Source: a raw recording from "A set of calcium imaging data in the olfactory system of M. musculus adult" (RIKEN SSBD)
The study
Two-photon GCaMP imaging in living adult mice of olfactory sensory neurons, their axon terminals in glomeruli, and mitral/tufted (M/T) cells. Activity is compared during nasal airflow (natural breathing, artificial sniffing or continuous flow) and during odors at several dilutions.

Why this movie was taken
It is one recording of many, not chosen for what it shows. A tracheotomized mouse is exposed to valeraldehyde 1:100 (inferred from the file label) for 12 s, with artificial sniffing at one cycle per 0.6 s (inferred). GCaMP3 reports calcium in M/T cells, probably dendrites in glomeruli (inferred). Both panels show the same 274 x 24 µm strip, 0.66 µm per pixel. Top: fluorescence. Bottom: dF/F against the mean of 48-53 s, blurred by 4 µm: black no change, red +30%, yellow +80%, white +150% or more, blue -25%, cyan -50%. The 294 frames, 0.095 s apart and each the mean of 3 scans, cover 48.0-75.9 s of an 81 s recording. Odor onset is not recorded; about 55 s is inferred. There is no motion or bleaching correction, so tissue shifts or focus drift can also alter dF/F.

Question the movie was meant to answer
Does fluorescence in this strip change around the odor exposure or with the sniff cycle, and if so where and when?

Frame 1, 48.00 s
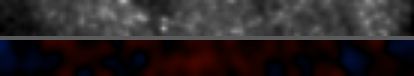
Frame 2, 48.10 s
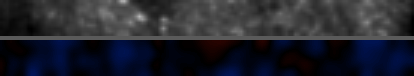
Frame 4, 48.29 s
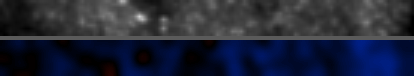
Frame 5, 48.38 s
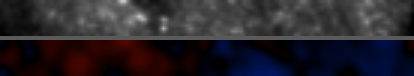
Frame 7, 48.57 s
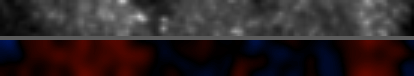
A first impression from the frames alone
Airflow-locked rhythm is redistributed after odor: nearly lost in the flank, roughly doubled in the bright-puncta neuropil. Seen and measured in earlier notes: before odor the bright-puncta neuropil, middle and flank share a rhythm of about ±7% at 0.60 s. After odor the bright-puncta neuropil swings about ±12%, the flank shows almost none, and the middle keeps only about ±3-5%. Bleaching should lower the steady level without enlarging one region's rhythm. Inference: a single odor exposure leaves an aftereffect of at least 8 s on how airflow drives different glomeruli, through adapted receptor neurons in strongly odor-driven glomeruli and weaker inhibition elsewhere. If so, airflow acts as a probe of each glomerulus's recent odor history.

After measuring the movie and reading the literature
After an odor, some glomeruli keep odor timing
In all four trials from one mouse field, after a 12 s odor the sniff rhythm nearly vanished in some glomeruli and grew in the bright tissue beside them, where it now peaked roughly 0.2 s later in each sniff, as it had during the odor; whether leftover odor or a lasting change in the circuit causes this is untested.

What cannot be tested comes first: there is no blank-air trial, odor trace, lower dose, receptor-axon movie or later follow-up of this field, so the cause is open. All evidence is four trials of one field.

A pump draws air through the nose at a steady pace (inferred), giving mitral/tufted glomeruli a 0.6 s rhythm even without odor. The first reader saw that after 12 s of valeraldehyde this rhythm was larger in bright-puncta tissue, smaller in the middle and nearly gone in the flank. This holds in 4 of 4 trials: the bright-puncta rhythm grows 1.7-fold in absolute fluorescence (1.3-1.4-fold relative to its raised mean), while the flank falls from 10.5-11.8% to 0.4-2.4%. The middle's loss varies from 17% to 76%. Motion, focus or bleaching would not readily change neighbours in opposite directions in time with the odor.

The reader measured size, not timing. Before odor the bright-puncta tissue and middle peak almost together (-13 to -16 degrees). After odor they differ by 138, 103, 136 and 141 degrees, within the same frames and whatever clock is used, with a step at the border between them. The bright-puncta tissue stays within 28 degrees of its late-odor timing for the 8 s recorded, whereas the middle returns near its airflow timing. Simply turning up the airflow drive would not delay the peak. 'Airflow as a probe of odor history' may still describe the right side, where mean and rhythm are suppressed.

Why the left stays late is inference. The left edge flares at onset, fades during odor and returns after offset at about three times baseline. A sensitive glomerulus depressed by strong odor and re-driven by residual odor would do this, and mitral/tufted glomeruli weakened at high concentration are reported. I put this at about 40%. Rebound or a persisting circuit state is close behind, about 35%. Several measurements weaken residual odor: the left edge's faint late-odor phase does not match its later phase (0 of 4), its lead at onset is only 0.01-0.10 s over the flank at equal fractions of peak, and it is not yet declining at 75 s in two of four trials.

Among papers opened, the nearest reports odor-evoked phase shifts in mitral cells; habituation lasting minutes and OFF responses are also known. Left as possibly new is the divergence in sniff phase between neighbouring tissue after the same odor. The probable source paper and the 'odor afterimage' paper could not be opened, so priority is unsettled.

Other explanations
1. Post-odor rebound or release from inhibition, with a persisting late phase (about 35%). For: growth begins as S/F collapse and lasts 8 s; L0 keeps rising; OFF-responding juxtaglomerular cells exist (PMC3578271). Against: L1/L2 are already late during odor.
2. The reader's account, airflow drive merely re-weighted by adaptation and weaker inhibition (about 15% for the left). For: F and S lose rhythm, M partly. Against: a gain change alone keeps phase; L2 separates from M by 103-141 deg in 4 of 4. It survives if changed inhibition also delays the peak.
3. Artefact of focus, motion, bleaching or scaling (about 3%). Against: opposite signs in neighbours, odor-locked course, 4 of 4, tiny sniff-locked shift. For: the control puncta (x 158-168) are not inert; their rhythm falls in main and _1 (0.0127 to 0.0072; 0.0135 to 0.0038) and their mean falls in _1 (0.188 to 0.155), probably neighbouring neuropil.
4. Amplitude scaling with raised mean: explains part of L2's growth, not its phase.
5. Drift with time without odor: needs blanks; onset and offset locking makes it unlikely.
Remaining probability: mixtures or unknown.

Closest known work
Nearest opened: PMC7378796 (passages): sniff locking and odor-evoked phase shifts in putative mitral cells. Same: odor moves sniff phase. Left as possibly new: phase staying shifted after the odor in one glomerular area while its neighbour returns.
PMC4585128 (passages): 30 s odor reduces later glomerular M/T odor responses for minutes, attributed to receptor-neuron adaptation. Same: post-odor depression. Differs: odor pulses, not air rhythm; no phase.
PMC11908152 (passages): sensitive M/T glomeruli can respond less at high concentration. Differs: the passages read do not cover post-odor rhythm.
PMC3578271 (passages): OFF and inhibited juxtaglomerular cells. Differs: cells, no sniff phase in passages read.
PMC13116878 (passages): airflow-dependent basal glomerular map. Differs: no sniff cycle.
PMC3610170 (passages): apparent offset responses from sniff bursts; here the rhythm's frequency stays constant.
PMC3761593 (Patterson 2013; not openable; title in a check's reference list), on an 'odor afterimage', may be nearer still.

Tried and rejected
Repeated frames, saturation, motion: too small to matter. Off-frequency null: left and middle rhythms exceed it except that M in _1 is small after odor; F and S post-odor lie near or modestly above it. Comparing absolute phase across separately fitted windows: rejected, since small frequency errors become large; even with one clock L2's own shift spans 84-161 deg, so the within-window L2-M difference carries the claim. 'L0 fires first by 0.09-0.19 s': withdrawn, because the threshold was in units of each region's own noise and favoured the quiet region; at equal fractions of peak the lead over F is 0.01-0.10 s, and at 10% noise gives false early crossings for L1, L2 or M in main, _1 and _4. Pre-odor L0 and post-odor S/F phases are too weak to read. A similar rhythm everywhere before odor fails for S and L0.

Could processing create it? Three-scan averaging to 0.095 s gives about 6.3 samples per cycle, which blurs but shifts all regions alike. Spatial averaging is not the cause: single columns show the same phases with a step at the border. The bottom dF/F panel was not used. Excerpting ends at 75.9 s, so duration and recovery are not known, and the clock across windows is extrapolated.

